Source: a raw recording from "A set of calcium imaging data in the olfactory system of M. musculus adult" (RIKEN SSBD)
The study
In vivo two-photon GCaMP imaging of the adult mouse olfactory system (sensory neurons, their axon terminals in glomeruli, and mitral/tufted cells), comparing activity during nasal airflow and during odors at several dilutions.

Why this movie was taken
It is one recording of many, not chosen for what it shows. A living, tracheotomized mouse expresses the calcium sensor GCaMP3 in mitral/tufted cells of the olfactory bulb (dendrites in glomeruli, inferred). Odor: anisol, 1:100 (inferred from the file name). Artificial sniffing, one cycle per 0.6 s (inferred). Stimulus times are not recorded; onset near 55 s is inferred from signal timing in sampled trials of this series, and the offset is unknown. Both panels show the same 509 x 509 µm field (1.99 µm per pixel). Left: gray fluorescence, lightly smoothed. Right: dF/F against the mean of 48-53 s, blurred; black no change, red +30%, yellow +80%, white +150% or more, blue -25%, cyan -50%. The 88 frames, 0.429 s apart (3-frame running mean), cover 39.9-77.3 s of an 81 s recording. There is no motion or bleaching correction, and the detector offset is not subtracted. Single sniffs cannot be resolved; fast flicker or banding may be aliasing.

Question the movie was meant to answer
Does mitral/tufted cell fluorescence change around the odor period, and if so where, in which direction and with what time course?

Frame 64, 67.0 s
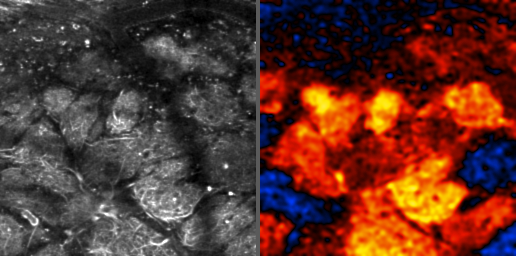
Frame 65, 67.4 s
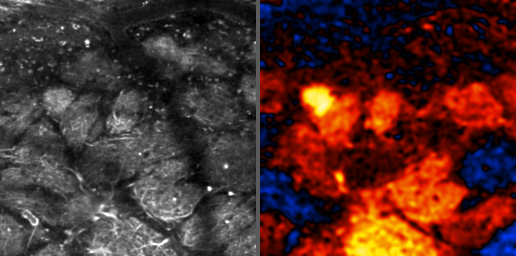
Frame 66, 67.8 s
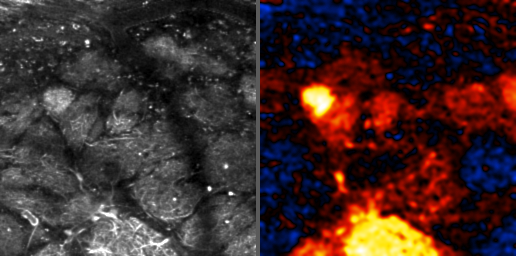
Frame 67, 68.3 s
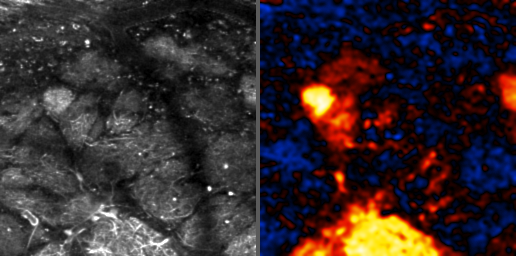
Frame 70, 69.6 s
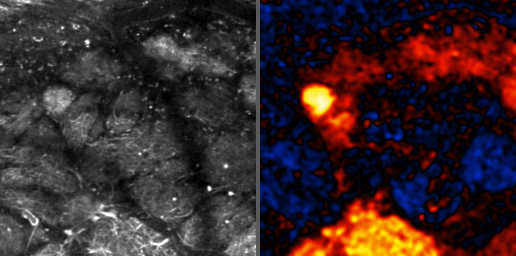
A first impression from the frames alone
Off-excitation follows three different histories: weak on-response, strong on-response that relaxes, and weak on-response with fast decay. Seen: as most glomeruli collapse at 67.0-68.3 s, three separated, sharply bounded tufts rise. The late-switching glomerulus goes from about 15-20% to 90-115%. The small rounded one, which had already peaked at about 130% at onset and sagged, rises again to 115-140%. The edge tuft goes from about 9% to 45%. Decays differ: the edge tuft is near rest by about 71 s, the late-switching one is at 5-10% by 77 s, and the small rounded one is still near 50%. GCaMP3 decay cannot explain the longest tail, because the large glomerulus emptied in little more than a second. Inference: a tuft with both on- and off-peaks suggests excitation masked by inhibition during odor. The pure late type could instead be a receptor-level off-response. Earlier notes report the same off-excited glomeruli in two repeats.

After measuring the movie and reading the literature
Three glomeruli brighten when most others switch off
In a mouse's smell-processing brain region, three of the mapped spots flared just as their neighbors went dark, in each of three repeats of one odor in one field, but why they flared, and whether the odor's end triggered it, is untested.

The tests that would settle the cause could not be run: there is no valve trace, varied duration, blank trial, dilution series or sensory-terminal movie. That the rises follow odor offset is inferred from their timing alone.

What is seen is clear. Mitral/tufted tufts in many glomeruli brighten at about 55.4 s, sag and collapse together after 67 s. Three sharply bordered regions rise as the others fall. In this movie the late glomerulus at the lower edge goes from about 20% to 98%, a small round one from 63% to 119%, and a tuft at the right edge from 5% to 45%. This holds in 3 of 3 regions and 3 of 3 trials, at 13 to 74 times the pre-odor noise, and the change maps agree at r>0.99. Tissue shift is at most 0.3 pixel. Frame averaging smears a step over about three frames but cannot create opposite changes in neighboring glomeruli. All this is one field, one odor and, inferred, one mouse.

The division into three histories is only partly right. The edge tuft is not a weak responder: its onset peak (39-50%) about equals its offset peak. It fades to 12-17% of that peak by about 60 s while a dark gap keeps about half, so stray light alone does not explain it. The small glomerulus also has both peaks. The late glomerulus has an onset peak of 51-63%, but it fades as the dark gap does, so it may be stray light and the reader's label may stand. Decays differ clearly only for the small one, still near 40% ten seconds later.

Other measurements complicate any simple scheme. A fourth, weak region rises to 12-15% with almost no onset response; a corner region climbs slowly from suppression in two of three trials; an upper-right region dips and then rises. One of two measured suppressed tufts is briefly released at offset, the other is not. The order of rises and falls differs between trials and is below the time resolution.

The best account is excitation held down while odor is strong, with the hold-down lifting before the drive has gone. Bulb inhibition, reduced sensory output and passage through a preferred concentration remain live, and for the late types a receptor-level offset response does too.

The nearest opened paper, by Homma and colleagues, already reports OFF glomerular regions, proves offset locking in cells by varying duration, and shows rebound in some inhibited cells. Mitral off-responses are called expected elsewhere, and non-monotonic M/T glomeruli are reported. What is left is a repeatable example of paired onset and offset peaks with different tails in M/T tufts. The probable source paper could not be read and may plot it.

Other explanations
Probabilities overlap, since several can act together.

1. Concentration-window crossing with residual odor (about 35%). For: near-equal ON and OFF peaks in the edge tuft, long tail in the small one. Against: the late region's OFF peak is 1.7-1.9 times its ON peak, and that ON peak may be stray light; the weak fourth region has almost no ON peak. Dilution test not run.

2. Receptor-level OFF response or sensory block lifting (about 25%). For: the weak, nearly purely late fourth region, and possibly the late glomerulus. M/T imaging cannot exclude it.

3. Intrinsic post-inhibitory rebound in M/T cells (about 10%). Against: the three strong regions stay above baseline during odor. For: the corner region goes from below baseline to above it in 2 of 3 trials.

4. Airflow, pressure, valve or solvent transient (about 10%). No blank trial. Against: few, specific regions, and a tail up to 10 s.

5. Fixed-delay late response not tied to offset (about 5%). Not excluded, since timing is the same in all three trials; coincidence with the collapse of ON glomeruli argues against it.

6. Motion, focus, display, averaging or sensor artefact for the OFF rises (<3%). Shift at most 0.3 px, sharp borders, same direction in the gray panel. The 3-frame mean only smears a step over about three frames.

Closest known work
Nearest: PMC3578271 (Homma et al. 2013, opened). Two-photon calcium imaging of mouse juxtaglomerular cells and glomeruli. OFF responses follow odor offset when duration is varied; of 91 responding glomerular regions 2% are OFF and 11% INHIBITED; 4 of 7 inhibited cells rebound; some cells turn from ON to INHIBITED at higher concentration. Same: offset excitation in glomeruli. Differs: synthetic dyes, 2 s pulses. Left as new: M/T tufts (inferred) with both ON and OFF peaks in 2 of 3 regions, with different tails, repeatable over three trials of a roughly 12 s odor.

PMC4219419 (opened, passages): mitral cells occasionally show off-responses, 'as expected', citing Davison and Katz 2007 and Kato 2012 (not opened). Cell bodies, not tuft maps.

PMC11908152 (preprint, opened, passages): nearly half of M/T glomeruli rise then fall with concentration, more so when sensitive; 'offset' had no match.

PMC8059884 (opened, passages): glutamate drive can be transient at onset or outlast odor, and M/T suppression is nearly always accompanied by glutamate suppression. Favors a presynaptic share.

PMC3610170 (opened, passages): in awake mice sniff bursts can mimic offset responses; here sniffing is artificial (inferred).

PMC6397952 (opened, passages): concentration-step coding, but 46/49 responses rise with increments and fall with decrements; not a close match.

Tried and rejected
- Motion or focus shift: rejected.
- Display cap hiding the small one's sag: rejected.
- Slow GCaMP3 decay: rejected for the rises; for the long tail, unlikely by comparison with ON tufts.
- Stray light as the cause of OFF rises: rejected, since neighbors are falling and borders are sharp. For ON peaks: argued against in the edge tuft, not excluded in the late glomerulus.
- My claim that no purely late type exists: withdrawn.
- My claim that OFF rises precede the ON collapse: withdrawn.
- Single global release of inhibition: not supported.
- Chance or selection: sham pixel tests 0% and about 1%.
- Opening a trial outside the list: refused. Two last searches were unavailable.

